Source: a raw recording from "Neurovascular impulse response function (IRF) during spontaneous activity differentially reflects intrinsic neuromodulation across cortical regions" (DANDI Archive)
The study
The authors use widefield imaging of dorsal cortex in awake, head-fixed mice to ask whether the coupling between spontaneous neuronal activity and haemodynamics depends on neuromodulation (norepinephrine or acetylcholine).

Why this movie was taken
It is one of many resting-state recordings collected to compare these signals across arousal states; this excerpt was not chosen for its content. No stimulus is given. Female Thy1-jRGECO1a mouse, window over one hemisphere, implanted electrode array (edges may show), anterior up, possibly rotated or mirrored. Left: jRGECO1a, population neuronal calcium. Middle: GRAB-ACh, acetylcholine. Right: total haemoglobin (blood volume) from reflectance. All show the same field as change from each pixel's clip median, so constant signal is removed; brighter is more. The calcium ring is a fixed feature. Single cells are not resolved; vessel artefacts can remain; motion and bleaching were not corrected for this clip. 181 frames, 0.3 s apart, 0 to 54 s; every second acetylcholine and haemoglobin frame is interpolated. No spatial scale. Body movement is highest at about 2-12 s, with a smaller rise at 26-28 s; whisking is mostly raised until about 28 s; pupil peaks at about 6-12 and 24-26 s.

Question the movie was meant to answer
How do calcium, acetylcholine and blood volume vary across the cortex during spontaneous behaviour, and how are they related in time and place?

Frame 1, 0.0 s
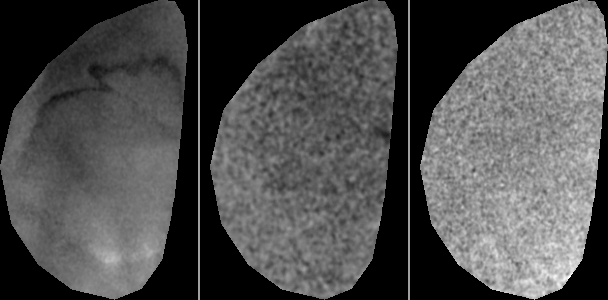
The dorsal cortex of this awake mouse couples three processes. Excitatory neurons, chiefly pyramidal cells under the Thy1 promoter, carry jRGECO1a, so each pixel sums calcium from many cell bodies, dendrites and axons. Basal forebrain cholinergic axons release acetylcholine onto this network, usually more strongly when the animal is aroused, and GRAB-ACh reports it outside cells. Arterioles dilate in response to neuronal, glial and neuromodulatory signals, so blood volume normally follows local activity by about a second or more. Acetylcholine and norepinephrine may also act on vessels directly, so the recording asks whether that coupling shifts with arousal.

Just before the main bout of movement, activity is uneven: calcium is highest in two small posterior patches, probably in visual and medial (retrosplenial) cortex, and lower over anterior and lateral central cortex. The dark winding anterior line is part of the fixed ring, so its sharp edge is not a boundary of silent neurons. Acetylcholine looks low and diffuse, lowest anteriorly and medially, within a noisy signal. Blood volume is fairly even but higher posteriorly. That matches the calcium gradient only loosely, and one frame cannot show whether the vessels are responding to those neurons or to earlier activity.

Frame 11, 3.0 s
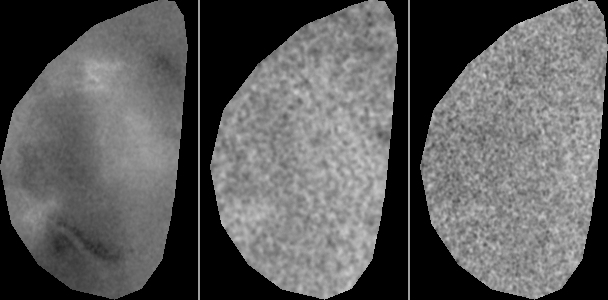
The cortex is moving into the movement bout, and its three signals separate. Pyramidal populations switch quickly: calcium leaves the posterior patches, flares along lateral and posterolateral cortex near 0.9 s, and drops widely by 1.5 s. Posterolateral (probably visual) cortex then flares again at 2.1 s and is low by 3.0 s. From 2.4 s calcium is raised in medial central cortex, probably hindlimb, trunk and motor areas, peaking at 2.7 s as movement begins.

Acetylcholine makes most of its rise in the first 1.2 s, before the recorded body movement but while the mouse is already whisking, and then climbs slowly. Basal forebrain axons may therefore be recruited with whisking or arousal rather than by movement of the body. At 2.4 s its medial and posterior emphasis resembles the calcium map in the same frame. Blood volume instead falls from its early posterior high to a low near 2.4 s, then partly recovers. Vessels may be following the calcium drop at 1.5-1.8 s, or noradrenergic constriction may contribute; norepinephrine is not measured here.

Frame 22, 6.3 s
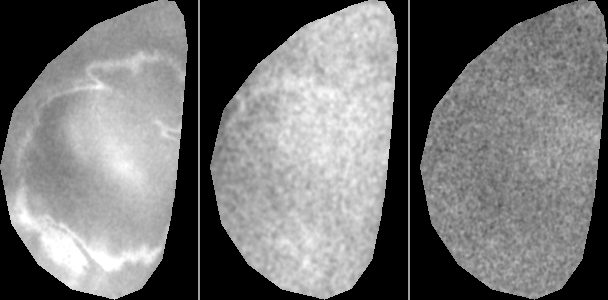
The aroused, moving mouse now drives two cortical populations at different times. Pyramidal calcium in medial central cortex, probably limb, trunk and motor areas, stays raised from 3.3 s, then strengthens and broadens between 5.1 and 6.3 s, ending as an oblique band reaching toward parietal cortex. Posterior, probably visual, cortex is low at 4.2 s, flares at 4.5-4.8 s, barely dips, then surges by 5.7 s. Locomotion and arousal are known to raise visual cortical gain, a possible cause here.

Acetylcholine climbs to 4.8 s, falls by more than half by 5.4 s and is recovering at 6.0 s, so release is fluctuating within the bout rather than rising steadily. The higher value at 6.3 s is interpolated, which leaves its timing uncertain.

Blood volume falls over most of the cortex by 4.2 s and recovers by 6.0 s, but from 3.6 s it keeps a relative medial excess of about 0.2-0.3 uM. That excess appears about a second after medial calcium rose, as expected of vessels dilating locally within a wider constriction.

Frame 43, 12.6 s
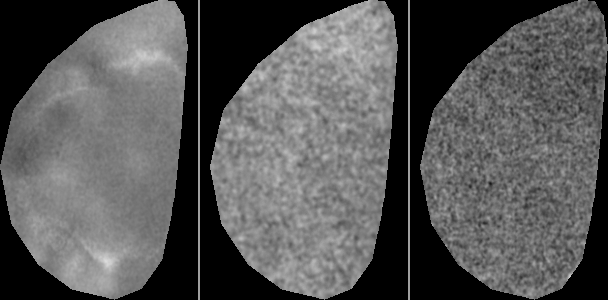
The cortex stays strongly active through the end of the movement bout, with two broad peaks. Calcium is high almost everywhere at 6.6 s and reaches its highest overall level so far at 10.8 s, before falling to near its middle level by 12.0-12.6 s. Local patterns keep switching within this: the medial band weakens at 7.2 s, returns at 7.5 s and fades by 9.6 s. At 10.5 s a narrow streak ignites farther anterolaterally, probably in forelimb or whisker somatosensory cortex, while posterior, probably visual, cortex flares again; the streak is gone by 11.4 s. By 12.6 s calcium is low only laterally and remains raised frontally.

Acetylcholine peaks with both broad calcium peaks, at 6.6 and 10.8 s, and falls to less than half in between, so cholinergic drive or a shared signal follows the whole-cortex excitation as well as the slower arousal state. It is near its middle level by 12.6 s.

Blood volume declines through the interval, with a relative excess near the midline at 7.2 and 9.6 s and a low anteriorly at 11.4 and 12.6 s. At the 10.5 s streak it shows no separate local rise, so the response there may be too small to see within the widespread fall.

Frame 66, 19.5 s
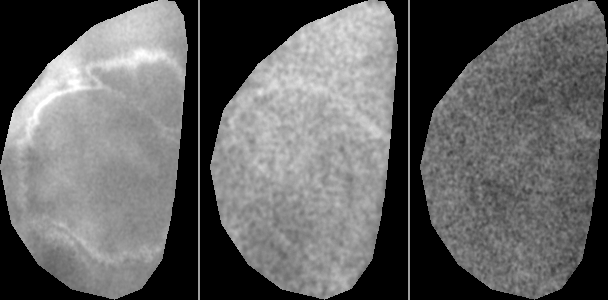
The cortex stays intermittently active: body movement has eased but whisking persists, and acetylcholine falls and rebounds twice. Pyramidal calcium is low over central cortex at 13.8 s, while anterolateral and lateral margins are raised. A frontolateral focus flashes at 14.7-15.3 s. Posterolateral, probably visual, cortex flares at 16.2 s as anterolateral cortex falls, and by 17.1 s this reverses, with the frontolateral focus lit again, probably in orofacial or whisker motor cortex. Its diffuse halo suggests real activity, although its core overlies the fixed ring. Calcium then spreads, and anterior cortex stays raised from 17.7 to 19.5 s.

Acetylcholine is lowest at 14.4 and 17.4 s and high at 15.6-16.2 s and from 18.6 s, so release may vary within an aroused state. Blood volume reaches its low at 13.2 s, peaks at 15.0 s, is low at 16.2 s, recovers by 17.4 s and falls again by 19.5 s, roughly opposing acetylcholine. Noradrenergic constriction accompanying cholinergic drive could explain this; residual haemoglobin absorption, left after the authors' correction, could too. The oblique anterior line changes in both fluorescence signals, pointing to a vessel, array edge or motion rather than release.

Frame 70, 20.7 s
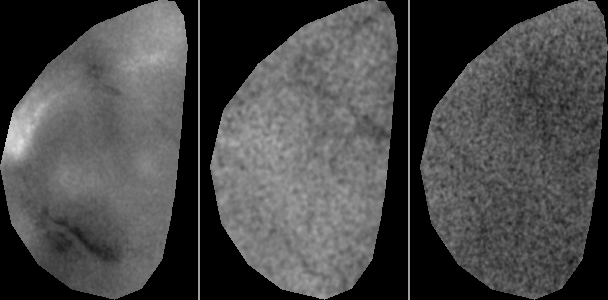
Excitatory activity shifts from a broad anterior state to a local lateral one within about a second. Anterior and anterolateral calcium stays high until 19.8 s, then roughly halves by 20.1 s, leaving a small anterolateral focus that spreads across the fixed ring into neighbouring cortex, which argues for real activity. As it fades, calcium rises at the lateral margin by 20.4 s and strongly by 20.7 s, probably in orofacial somatosensory cortex engaged by whisking or face movement. This may be sequential recruitment or a travelling wave; frames 0.3 s apart cannot separate them. Posterolateral, probably visual, cortex dips at 19.8 s, partly recovers, then falls again at 20.7 s; the ring probably exaggerates its sharp line.

Acetylcholine holds a high plateau to 19.8 s and is declining by 20.4 s, most anteriorly, as anterior calcium falls. Blood volume keeps falling over the whole field, from about -0.5 to -0.7 uM, lowest medially, and does not rebound as acetylcholine falls. A delayed vascular response fits this better than simultaneous haemoglobin absorption would.

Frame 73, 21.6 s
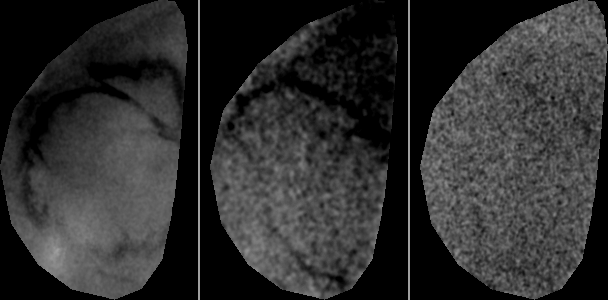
Excitatory activity probably passes backward from lateral cortex. The lateral flare is much weaker by 21.0 s; at 21.3 s raised calcium lies slightly behind it, and by 21.6 s a small focus remains at the posterolateral margin, near visual cortex, which has recovered from its dip. This could be a travelling wave or separate sensory areas activating in turn.

Anterior calcium and acetylcholine then plunge together by 21.6 s. Diffusing acetylcholine should not stop at a sharp oblique border, and the fixed ring and lines darken at the same moment, so brain displacement or changed light near the array probably dominates. Acetylcholine also falls more mildly behind that border, so some decline in release remains possible.

Blood volume does not move with this plunge: it stays at its lowest level of the recording so far from 21.0 to 21.6 s, everywhere. The vessels are therefore still constricted, or poorly filled, at least 1.5 s after the broad anterior activity ended.

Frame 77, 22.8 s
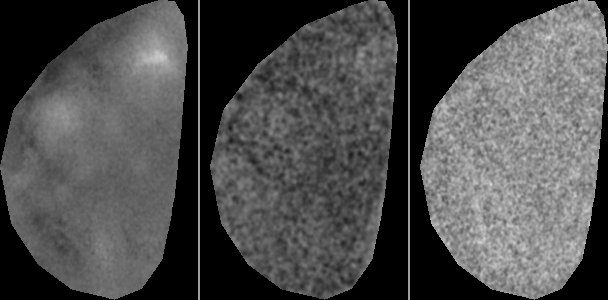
Excitatory activity breaks into brief, separate foci rather than continuing backward as one wave, so the travelling-wave reading of the last note weakens. The posterolateral focus is gone by 21.9 s, when the anterolateral margin rises. Calcium is then raised at the lateral margin and in lateral, probably somatosensory, cortex at 22.2 s. Posterior, probably visual, cortex flares only at 22.5 s, alongside frontal, probably secondary motor, cortex. By 22.8 s the frontal and lateral foci are strongest; long-range cortical connections or shared thalamic input could link them. The frontal focus has a broad halo, suggesting real activity, though its sharp core lies near the fixed ring.

Acetylcholine falls further, mostly medially, to its lowest value so far at 22.2 s, then partly recovers as its sharp border fades, so artefact still contaminates the anterior drop. Blood volume now turns: from its low at 21.6 s it rises by about 0.8 uM within 0.6 s and a little more by 22.8 s, almost evenly across the field and even while acetylcholine recovers, so absorption alone fits poorly. Widespread vessel dilation, perhaps as constriction eases, is plausible, although so fast and even a step right after the disturbance at 21.6 s may include artefact; it does not map onto the new foci.

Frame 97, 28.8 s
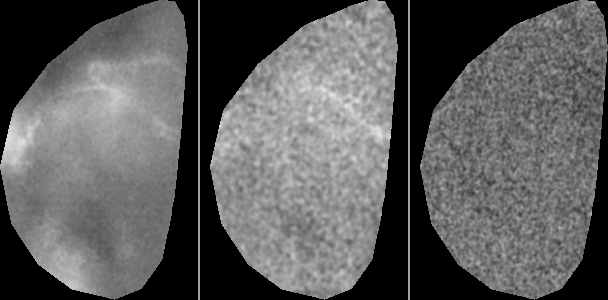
A broad posterior and medial flare is followed by local filling of the posterior vessels, and then the cortex swings back to high acetylcholine and low blood volume around the second, smaller bout of movement. At 23.1-23.4 s calcium rises over medial central and posterior, probably visual, cortex together, the widest activation since 19.5 s, and fades by 23.7 s. Blood volume peaks at 24.0 s, about 0.3 uM higher posteriorly than elsewhere, so delayed dilation over the active area fits well. It falls everywhere by 25.2 s, partly recovers by 27.6 s and is low again at 28.8 s, deepest anteriorly; noradrenergic constriction could explain these falls.

Pyramidal calcium keeps changing place: lateral and posterior foci at 25.8 s, anterior and central cortex at 26.7 s. Posterolateral cortex is deeply low at 27.9 s but raised at 28.8 s, alongside a strong lateral-margin flare, probably orofacial or whisker somatosensory.

Acetylcholine recovers by 24.6 s, dips at 25.8 s, mostly anteromedially and near the pupil peak, so release is not simply tracking pupil size. It then rises abruptly between 28.2 and 28.8 s, least posteriorly. The oblique line brightens in both fluorescence signals at that moment, so motion or residual absorption may inflate the anterior part.

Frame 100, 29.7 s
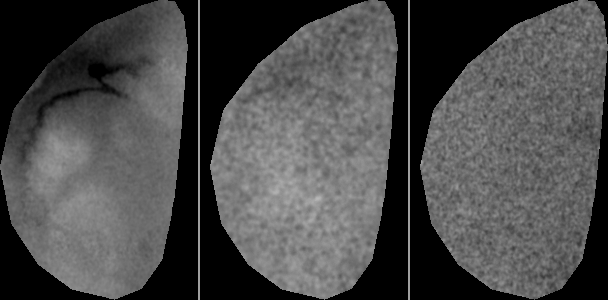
As whisking subsides, excitatory activity moves through different areas in under a second. The lateral-margin flare has reversed to a local low by 29.1 s, when an oblique focus, probably in motor cortex, lights up. That focus is gone by 29.4 s as posterior, probably visual and parietal, cortex flares. By 29.7 s calcium is strongest in lateral central cortex, probably whisker somatosensory, with a weaker patch behind it, while anterior and anterolateral cortex is deeply low. This order jumps between areas, fitting shifting network states better than one smooth wave. The broad patches look neuronal; the sharp bright or dark ring features do not.

Acetylcholine declines from 28.8 s, first and most anteriorly: at 29.4 s it is already near its middle level there but still raised over central and posterior cortex. No sharp border cuts the decline, unlike at 21.6 s, but anterior calcium falls in the same frame, so a shared signal is as possible as falling cholinergic drive. Blood volume falls further to 29.4 s, then recovers slightly without any clear match to the new foci, as expected if vessels respond more slowly.

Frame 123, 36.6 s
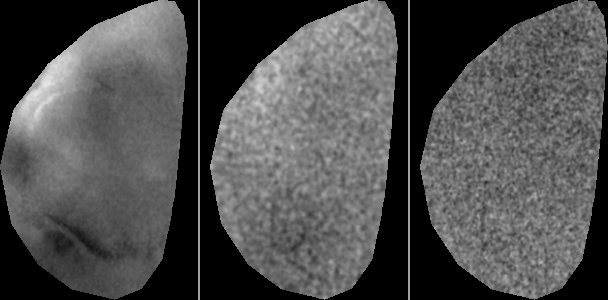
The cortex falls briefly into a low-acetylcholine, higher-blood-volume state after whisking subsides, then partly reverses. Acetylcholine is lowest at 30.6 s, mostly medially and anteriorly, and recovers by 33.6 s. Blood volume climbs slowly, peaks at 33.6 s, falls by 34.2 s, rebounds at 35.4 s and is low again at 36.6 s, deepest anteriorly. Easing noradrenergic constriction could explain the climb, as could a delayed response to earlier neuronal activity.

Pyramidal activity keeps relocating: lateral central cortex at 30.3-30.9 s, the lateral margin at 31.2 s, parietal and posterior cortex at 32.1 s, medial central cortex at 32.4 s, and a very strong lateral-margin flare at 33.9 s, probably orofacial or whisker cortex. At 34.8 s calcium rises almost everywhere, most over posterior, probably visual, cortex; 1.2 s later posterior vessels hold a relative excess of about 0.3 uM over anterior ones, which fits delayed local dilation. Posterior calcium is then deeply low from 35.4 to 36.6 s, while the anterolateral margin flares at 36.6 s.

Acetylcholine closely shares calcium's map in the same frame at 30.0, 32.4 and 36.6 s. Fast regional release could produce this, but so could optical crosstalk, so I cannot call it local release.

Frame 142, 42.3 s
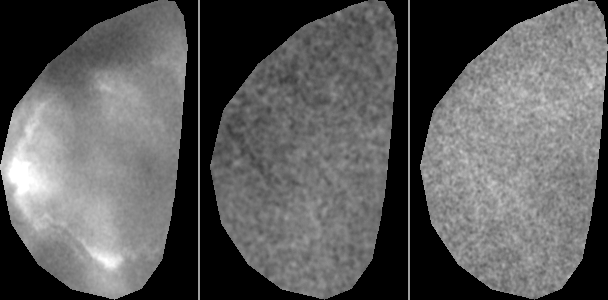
The cortex, now without marked body movement, still cycles between network states and ends with low acetylcholine and high blood volume. Pyramidal calcium leaves the anterolateral margin for a small lateral focus at 37.5 s, spreads across lateral central, probably somatosensory, cortex by 38.4 s, then fades widely by 39.0-39.6 s. At 40.8 s a flare covers most of the cortex, strongest at the lateral margin; a broad band into medial, probably limb and motor, areas follows at 41.4 s. Posterolateral, probably visual, cortex flares strongly at 42.0 s and lateral cortex at 42.3 s, while the ring exaggerates the sharp posterior streak.

Acetylcholine resembles the calcium map at 38.4, 41.4 and 42.0 s. Its lateral low at 42.3 s, where calcium is highest, is an interpolated value that could not show so brief a flare, so it says nothing against crosstalk. Its overall fall fits waning cholinergic drive.

Blood volume rises anterolaterally by 38.4 s, about 1-2 s after calcium was high along the anterolateral and lateral margins, then dips slightly by 40.8 s and is broadly high at 42.3 s, mostly over lateral and medial central cortex. Delayed local dilation fits both rises, perhaps with easing constriction.

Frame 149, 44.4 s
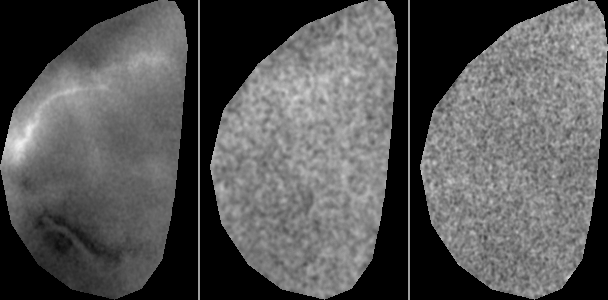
The cortex swings back toward high acetylcholine and lower blood volume without a marked movement bout. Pyramidal activity leaves lateral cortex by 42.6 s and jumps to the anterolateral margin, probably orofacial or whisker cortex, at 42.9 s. At 43.2 s a frontal medial focus, probably secondary motor cortex, joins two lateral-margin foci, perhaps through long-range connections. These foci fade by 43.5-43.8 s, when calcium is raised more diffusely across anterior cortex and posterolateral, probably visual, cortex becomes deeply low; the anterolateral margin flares again at 44.4 s. The halos look neuronal, while the fixed ring exaggerates the sharp lines.

Acetylcholine stays low through 43.2 s, then climbs to 44.4 s over anterior and central cortex and least posteriorly, suggesting renewed basal forebrain drive. At 43.8 s it is low at the posterior calcium trough. Blood volume shows no matching local rise, so absorption explains this poorly; regional release or crosstalk remains possible.

Blood volume, still high at 42.9 s, falls broadly by 43.8 s. Calcium had fallen widely at 42.6 s, so vessels may be losing neuronal drive; noradrenergic constriction could add to this.

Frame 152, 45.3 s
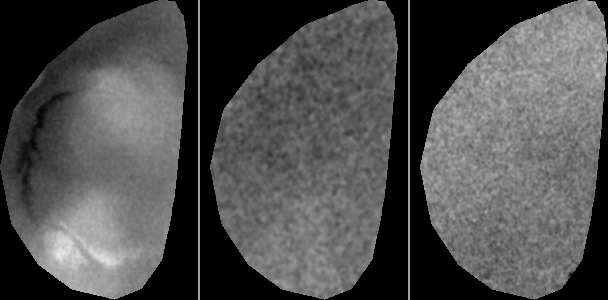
The cortex reverses its front-to-back activity pattern within about 0.6 s. Pyramidal calcium stays high along the anterolateral margin, with a deep posterolateral trough, through 44.7 s. By 45.0 s both have largely gone and a sharp frontal low appears. At 45.3 s posterior, probably visual, cortex and medial anterior, probably limb-motor, cortex flare together while lateral and frontal cortex fall low. Two broad, separated patches suggest a network-state switch, perhaps through shared thalamic or cortical input, rather than a wave; the sharp lines remain suspect.

Acetylcholine falls by 45.0 s, most anteriorly, and stays relatively higher posteriorly, so the renewed cholinergic drive I proposed at 44.4 s was brief at most. Its anterior fall coincides with the anterior calcium fall and is quick for a receptor-based sensor, which makes crosstalk or another shared signal a likely contributor.

Blood volume holds a relative high anteriorly and laterally and a low posteriorly, the calcium pattern of 44.4-44.7 s rather than of the moment. Delayed neurovascular responses fit well: vessels still reflect the earlier anterolateral activity and posterior trough, and show no response yet to the posterior flare.

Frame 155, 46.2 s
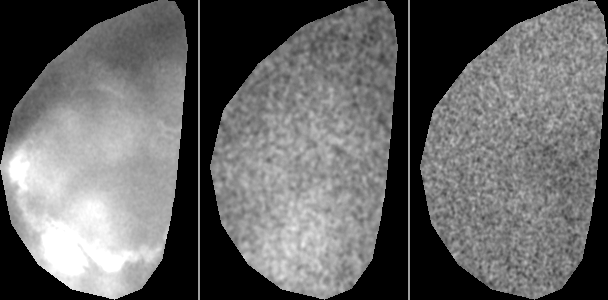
Posterior and lateral cortex join in one of the strongest excitatory flares so far, after a short relay through other areas. The medial anterior calcium patch fades by 45.6 s while the posterior, probably visual, patch persists. By 45.9 s that patch is weak, and an oval focus lights up in lateral, probably whisker somatosensory, cortex beside a smaller lateral-margin focus. At 46.2 s the margin and posterior cortex surge, central cortex is broadly raised, and frontal cortex stays low. Posterior cortex is re-recruited, so shared thalamic or long-range cortical input fits better than one travelling wave; the ring probably inflates the brightest edges.

Acetylcholine, lowest anteriorly and laterally at 45.6 s, rises over central and posterior cortex by 46.2 s, closely matching the calcium map in both measured frames. Regional release is possible, but so is crosstalk; the intermediate value is interpolated. Blood volume is lowest posteriorly at 45.6 s, then recovers there by about 0.2 uM at 46.2 s while slipping anteriorly. Posterior vessels may thus be starting to fill 0.9 s after the 45.3 s flare.

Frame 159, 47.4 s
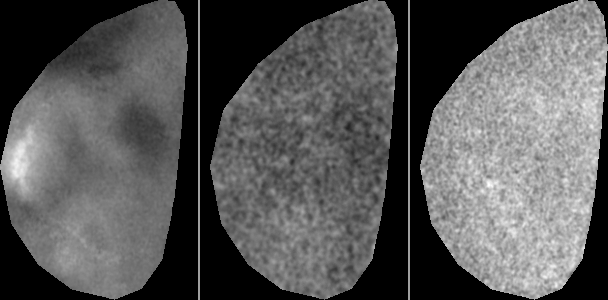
Visual cortex fires repeatedly before the posterior flare ends, and the vessels now fill. At 46.5 s calcium collapses laterally and posterolaterally, leaving an oval focus in medial central, probably limb or motor, cortex and a patch in medial posterior cortex. Posterolateral, probably visual, cortex reignites at 46.8 s and fades by 47.1 s, while its medial neighbour stays raised. By 47.4 s activity has left posterior cortex for the lateral margin, and the medial central focus has become a local low. Recurrent excitation followed by inhibition or withdrawn input could cause such reversals. The ring probably sharpens the posterior line and the anterolateral arc at 47.1 s.

Acetylcholine falls broadly, and posterior cortex keeps a relative excess through 47.1 s. Blood volume rises there too, so absorption cannot easily explain that excess; crosstalk could.

Blood volume climbs to its highest level so far, 1-2 s after the flares. It rises about 0.8 uM over posterior, medial central and lateral cortex, where calcium flared, and less than half as much anteriorly. Delayed neurovascular dilation therefore fits in place as well as time; the smaller rise over low-calcium anterior cortex suggests that wider constriction is also easing or that the response spreads.

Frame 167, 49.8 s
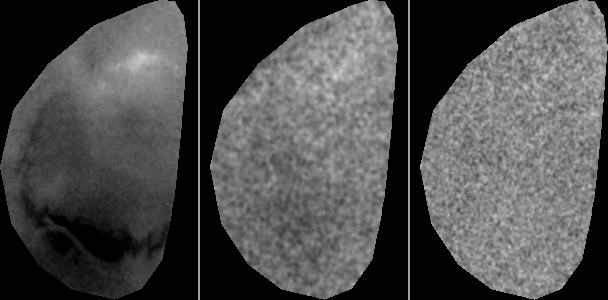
Excitatory activity swings from posterior and medial cortex to frontal cortex as the network returns toward high anterior acetylcholine and falling blood volume. Posterior, probably visual, cortex reignites at 47.7-48.0 s. By 48.3 s a broad medial central flare, probably in limb and motor areas, joins it, then shrinks to a small focus by 48.6 s as the anterolateral margin lights up. Frontal calcium plunges at 48.9 s while medial posterior, probably retrosplenial, cortex stays raised; by 49.5 s this front-to-back pattern has reversed, and the posterior trough deepens at 49.8 s. The fixed ring exaggerates both extremes, but the broad frontal halo looks neuronal.

Acetylcholine is lowest in lateral central cortex at 48.0 s and anteriorly at 49.2 s, then rises by 49.8 s, most anteriorly and least posteriorly, again like calcium in the same frame. Renewed cholinergic drive is plausible, as is crosstalk.

Blood volume holds its high plateau until 49.2 s, through the repeated posterior and medial flares, and only then drops by about 0.4 uM. Calcium has been low over most of the cortex since 48.9 s, so loss of neuronal drive with a vascular delay explains the drop; noradrenergic constriction could add to it but is not required.

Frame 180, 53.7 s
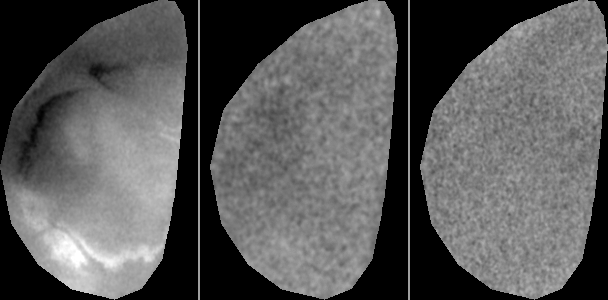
The cortex passes through its quietest moment, and frontal vessels appear to follow the frontal neurons. Calcium falls almost everywhere from 50.1 s to its lowest overall level at 50.7 s, deepest posteriorly; network excitation has withdrawn across areas at once. As the frontal focus fades, blood volume rises slightly over anteromedial cortex by 50.4 s and at 51.0 s is about 0.3 uM higher anteriorly than elsewhere, echoing the calcium pattern of 49.5-49.8 s. Delayed neurovascular dilation fits. By 51.6 s this rise is subsiding.

Posterior calcium recovers from the medial side at 51.0 s and flares at 51.9 s; at 52.8 s posterior vessels are slightly fuller than their neighbours, again about a second later. An anterolateral focus lights up at 52.2 s, a small one, probably in whisker somatosensory cortex, at 52.5 s, and an anterolateral one again at 53.1 s. By 53.7 s posterior, probably visual, and medial central cortex surge while lateral cortex falls low; the fixed ring exaggerates both extremes.

Acetylcholine is low from 50.4 to 51.6 s, around the calcium trough, and recovers by 52.2 s, consistent with release and cortical excitation waning together. Its lateral low at 53.4 s resembles calcium's, so crosstalk remains possible.

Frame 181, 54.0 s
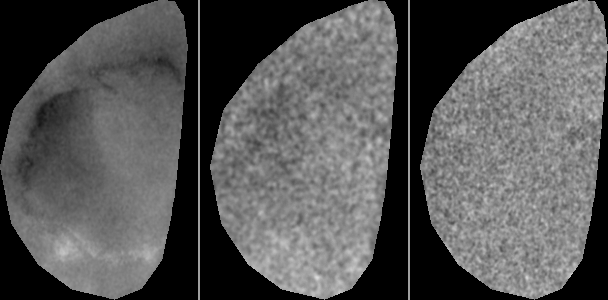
The posterior flare collapses within one 0.3 s frame, so the input or recurrent excitation driving it has probably largely stopped, and the remaining signal may include the sensor's own decay. Posterior, probably visual, cortex keeps only a weak posterolateral focus and a fainter medial patch, and calcium also falls in medial central cortex. Lateral, probably somatosensory, cortex stays low, while the anterolateral margin and, slightly, the frontal tip recover. The cortex therefore becomes more even rather than passing activity to a new focus; the sharp arcs follow the fixed ring.

Acetylcholine keeps its lateral low and a posterior excess, which still matches the weaker calcium pattern left in this frame. The previous acetylcholine value is interpolated, so there is no measurement at the height of the flare, and this frame cannot show whether the excess outlasted it. Blood volume is slightly higher than in the last measured frame, with at most a faint posterior excess. Any delayed dilation after this flare would fall beyond the clip.

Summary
Pyramidal neurons signal across the cortex through local and long-range connections, basal forebrain axons release acetylcholine onto them, and vessels respond more slowly to neurons and neuromodulators. Acetylcholine rose before the recorded body movement, while the mouse was already whisking, and peaked at 6.6 and 10.8 s together with the broadest calcium peaks, as medial central, probably limb and trunk, cortex became active. Calcium then kept relocating within 0.3-1 s among posterior (probably visual), lateral (probably somatosensory) and frontal areas. The order mostly jumped, which fits shifting network states better than one travelling wave. Strong flares came at 23.1, 34.8, 40.8 and 46.2 s, and the quietest moment at 50.7 s.

Blood volume had two parts. Its field-wide level swung over seconds, tending to fall 0.6-1.8 s after acetylcholine rose: lowest at 20.4-21.6 s, highest at 47.4-49.2 s. Beneath this, relative local blood volume followed relative local calcium by about 1.2 s.

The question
Partly. Calcium is local and fast. Acetylcholine has a broad component that rises and falls with overall calcium (r about 0.8) and was highest during the movement bout; cholinergic axons are known to carry such a cortex-wide behavioural-state signal (PMC10238096). Its local pattern copies calcium's in the same frame. Once the field-wide level is removed, blood volume follows calcium in place and time (r about 0.4 at 1.2 s, well above chance); examples are the posterior rise at 24.0 s, the anterolateral rise at 38.4 s, the filling at 47.4 s and the frontal rise at 50.4-51.0 s. This local coupling was similar in the first, more aroused half and the second. Field-wide coupling was not: high calcium preceded low blood volume in the first half (r about -0.5 at 1.8 s), whereas in the second half the relation was weakly positive and within chance. That hints that arousal changes global rather than local coupling, but one short clip without norepinephrine measurement or motion correction cannot establish it.

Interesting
1. Field-wide blood volume often opposes acetylcholine, with a delay. The authors corrected fluorescence for haemoglobin absorption, and the delay argues against an instantaneous optical cause, so arousal-linked noradrenergic constriction is a reasonable guess. The relation here is barely beyond chance; another clip of this mouse shows it more strongly, while a different mouse without an array shows acetylcholine and blood volume rising together first and opposing only 2-3 s later. Confidence: moderate for this mouse, low for the cause. Test: norepinephrine imaging and adrenergic blockade.

2. Frontal and posterior cortex can reverse their balance within about 0.6 s (44.7-45.3, 48.9-49.5 s). Over the whole clip they rise and fall together (r about 0.3) and oppose each other only once their shared level is allowed for. Competing networks or shifting thalamic drive could produce the reversals. Confidence: high for these events, low as a rule. Test: lagged correlations in many mice, with thalamic silencing.

3. Local acetylcholine tracks local calcium (r about 0.7) at zero lag with almost no memory of calcium 0.6 s earlier, as it also does in another clip of this mouse, but much less in a mouse carrying a norepinephrine sensor. A receptor-based sensor reporting regional release would be expected to lag or persist, so crosstalk probably contributes. In a comparable two-colour microscope jRGECO1a supplied 3-9% of the GRAB-channel light, and physiological covariance was thought to dominate (PMC11177117); the slope here, about 0.17, is larger than that leak alone would give. Confidence: low. Test: single-sensor mice, and imaging of cholinergic axons.

